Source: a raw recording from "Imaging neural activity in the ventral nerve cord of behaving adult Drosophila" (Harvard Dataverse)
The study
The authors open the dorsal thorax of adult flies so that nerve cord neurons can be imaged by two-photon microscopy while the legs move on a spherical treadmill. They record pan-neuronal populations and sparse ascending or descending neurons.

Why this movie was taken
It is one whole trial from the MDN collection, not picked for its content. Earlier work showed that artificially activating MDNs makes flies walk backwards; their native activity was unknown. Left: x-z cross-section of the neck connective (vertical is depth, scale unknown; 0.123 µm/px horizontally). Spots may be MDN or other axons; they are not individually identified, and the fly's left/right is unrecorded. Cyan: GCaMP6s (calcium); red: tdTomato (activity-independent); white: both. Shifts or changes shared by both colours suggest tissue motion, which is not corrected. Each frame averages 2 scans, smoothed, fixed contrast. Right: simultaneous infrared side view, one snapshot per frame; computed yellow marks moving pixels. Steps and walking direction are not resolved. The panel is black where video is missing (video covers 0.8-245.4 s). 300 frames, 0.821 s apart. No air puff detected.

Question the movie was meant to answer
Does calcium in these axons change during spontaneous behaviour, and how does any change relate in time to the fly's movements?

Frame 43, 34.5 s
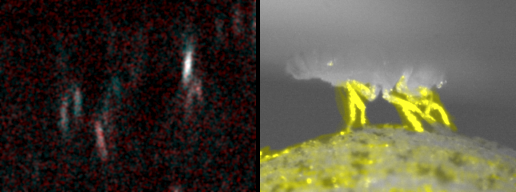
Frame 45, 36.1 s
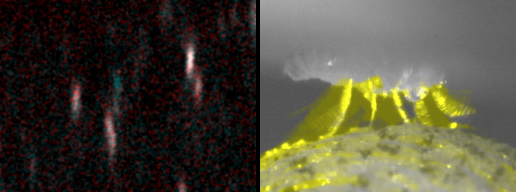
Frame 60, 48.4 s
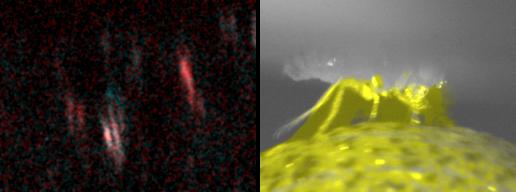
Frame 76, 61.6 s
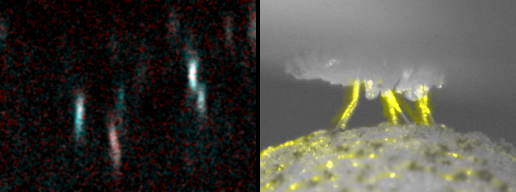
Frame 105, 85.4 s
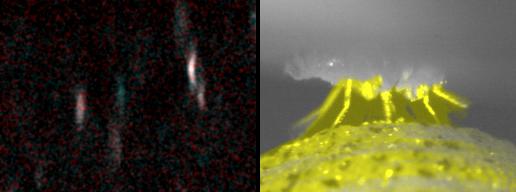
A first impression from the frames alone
Putative backward-walking axons hold their strongest calcium during a motionless stand, not during stepping. Seen: from 60.7-61.6 s GCaMP6s jumps in all three axons as the ball slows. It plateaus at about 63-73 s with legs and ball motionless from 66 s, while tdTomato and positions barely change and the deeper axon stays tdTomato-rich. Through long walking the same axons are tdTomato-rich. Known: artificial MDN activation makes flies walk backward, so a phasic stepping signal would be the simple expectation. Inference: native activity here may be tonic, supporting arrest, bracing or a backward-biased posture, with overt reversal needing stronger drive. Otherwise the labelled axons are not MDNs, or the line includes a rest- or halt-related cell. In two earlier trials of this fly, stillness alone was not sufficient (one 27 s rest was mostly low).

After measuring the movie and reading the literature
Backward-walking axons light up when walking stops
In one fly, nerve fibres thought to command backward walking rose in calcium at all nine scored stops and stayed raised through six of the stands that followed, for about 7 to 31 seconds, but in the one recording of a second fly the signal fell at 8 of 12 stops.

Moonwalker descending neurons make flies walk backward when driven artificially. What cannot be tested here comes first: the axons were not traced, nothing was silenced, ball velocity is not available at video rate, and only two flies could be opened. Identity and cause are therefore inferred.

The observation itself holds. As the fly stops at 60.8-62.4 s, GCaMP6s rises about tenfold in the left axon and in the bright right axon's neighbour, and at least fourfold in the clipped bright axon, while tdTomato rises 1.1-1.6 times and the deep axon's ratio stays flat. Motion, focus, two-scan averaging or display scaling could not produce this. In this stand the signal falls with a time constant of 8-13 s, slower than the indicator, and reaches baseline about 3 s after walking resumes.

Across three trials of this fly, 9 of 9 scored stops show a rise, 6 large and 3 small. After the large ones the signal stays raised for the whole stand, about 7 to 31 s. Several measurements limit this. In the 13:00 trial standing as a whole is no brighter than moving (p=0.25). Some rests and brief pauses stay low, two rises begin before the ball stops, and high signal also occurs in motion. In the single movie of a second fly, 8 of 12 stops show a fall, though its stops often include front-leg movement.

Could each stop hide a backward step, as the paper's result would suggest? In the main movie the ball's best match between frames 75 and 76 is a 10 degree reverse rotation at the moment of the jump, but it barely passes my cutoff. It is the only one of the six large rises with such a rotation; before two others the ball still turns forward. Backward frames carry higher calcium in fly 3, show a trend at 13:00 and no relation at 13:15.

The nearest paper is the source, which reports MDN activity before brief backward walking. What is left as new is sustained activity as forward walking ends. Larval MDNs recruit Pair1 to halt forward movement, and adult Pair1 activation arrests walking; a few unidentified descending neurons are rest-active. I found no printed account of native MDN activity in a stand, within open papers.

An anti-forward drive that outlasts movement is my best guess at 35%. Tonic bracing, release from inhibition and off-target cells remain open. The next test is to align the ratio with measured ball velocity in every MDN fly of the archive.

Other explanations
1. Tonic arrest/bracing/posture signal independent of backward stepping, about 25%. For: 6 of 9 stands stay raised, and in several (73, 114, 144, 216 s) the level hardly falls or even rises before walking resumes. Against: it halves or more during the unchanged main stand; a 27 s rest (13:00) declines 0.96 to 0.63, a 22 s rest (13:15) stays near 1.0, a 7 s rest (164 s) reaches 0.7; two rises (144, 216 s) begin before the ball stops; fly 3 falls.
2. Axons inhibited during forward walking and released at stops, about 20%. For: lowest ratio (0.2-0.3) in long walking runs. Against: peaks far exceed quiet rests; rises occur in motion (30 s; 171 s at 13:00). Compatible with the lead.
3. Not MDNs but rest-, halt- or leg-pushdown-related cells in the line, about 15%. The paper ties pushdown to dMANs, and the MDN and MAN lines share VT50660-AD. Axons were not traced.
4. Tissue motion, focus, bleaching, saturation, display or averaging, about 3%. Each frame averages only 2 scans with fixed contrast, so averaging cannot make a 20 s signal; clipping lowers green peaks. Red clipping in the bright right axon (191 of 300 frames) can raise its ratio, but the left axon's red is hardly clipped (2 frames) and its raw green shows the same event. A single depth-blurred plane may merge axons, which would not create the rise.
Remainder: a fly-specific or unresolved cause.

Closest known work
Nearest: PMC6197219 (opened): recordings from the same collection; MDN events precede brief backward walking. Left as new: calcium rises at stops of forward walking in one fly, mostly without a resolved backward rotation, and stays raised in the stand.
PMC9605690 (opened, passages): a very small fraction of DNs encode rest, speculated to suppress other behaviours or maintain posture. Same idea; not identified as MDNs; backward walking not analysed.
PMC6097840 (opened, passages): larval MDNs drive backward and, through Pair1, halt forward locomotion. Artificial activation and larvae.
PMC8298091 (opened, passages): MDN-Pair1 circuit persists; adult Pair1 activation arrests forward walking. No native MDN recording in the passages read.
PMC11446846 (opened, passages): halt neurons FG, BRK, BB; MDN used as a backward-walk driver, not a halt signal.
PMC7710706 (opened, passages): circuits downstream of activated MDNs.
PMC13001486 (opened, passages): Inx8-knockdown flies pause instead of backing up on MDN activation; suggestive only.

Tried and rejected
Tissue-motion/focus artefact: rejected with tdTomato and the deep axon. Indicator decay as the cause of the main stand's tail: rejected (8-13 s vs about 3 s to baseline after walking resumes; an exponential fit to that last fall gave 0.3-0.7 s but used a baseline that was too high, so I do not rely on it). Stillness alone: rejected (low rests in fly 1; fly 3). A backward step as the general cause of stop rises: not supported (1 of 6 larger rises). One-dimensional ball shift: mixes yaw with pitch and hits the search limit; its positive/negative comparison gave p=0.0028, 0.027, 0.063 in fly 1's trials and 0.14 in fly 3, partly counting tiny settling shifts, so not relied on. Fly 3 as a clean rest control: weak, because the stops viewed include front-leg movement or grooming. Deep-axon ratio at 13:00 is unstable (1.79 still vs 1.19 moving), so it is a usable control only at 13:35 and 13:15.

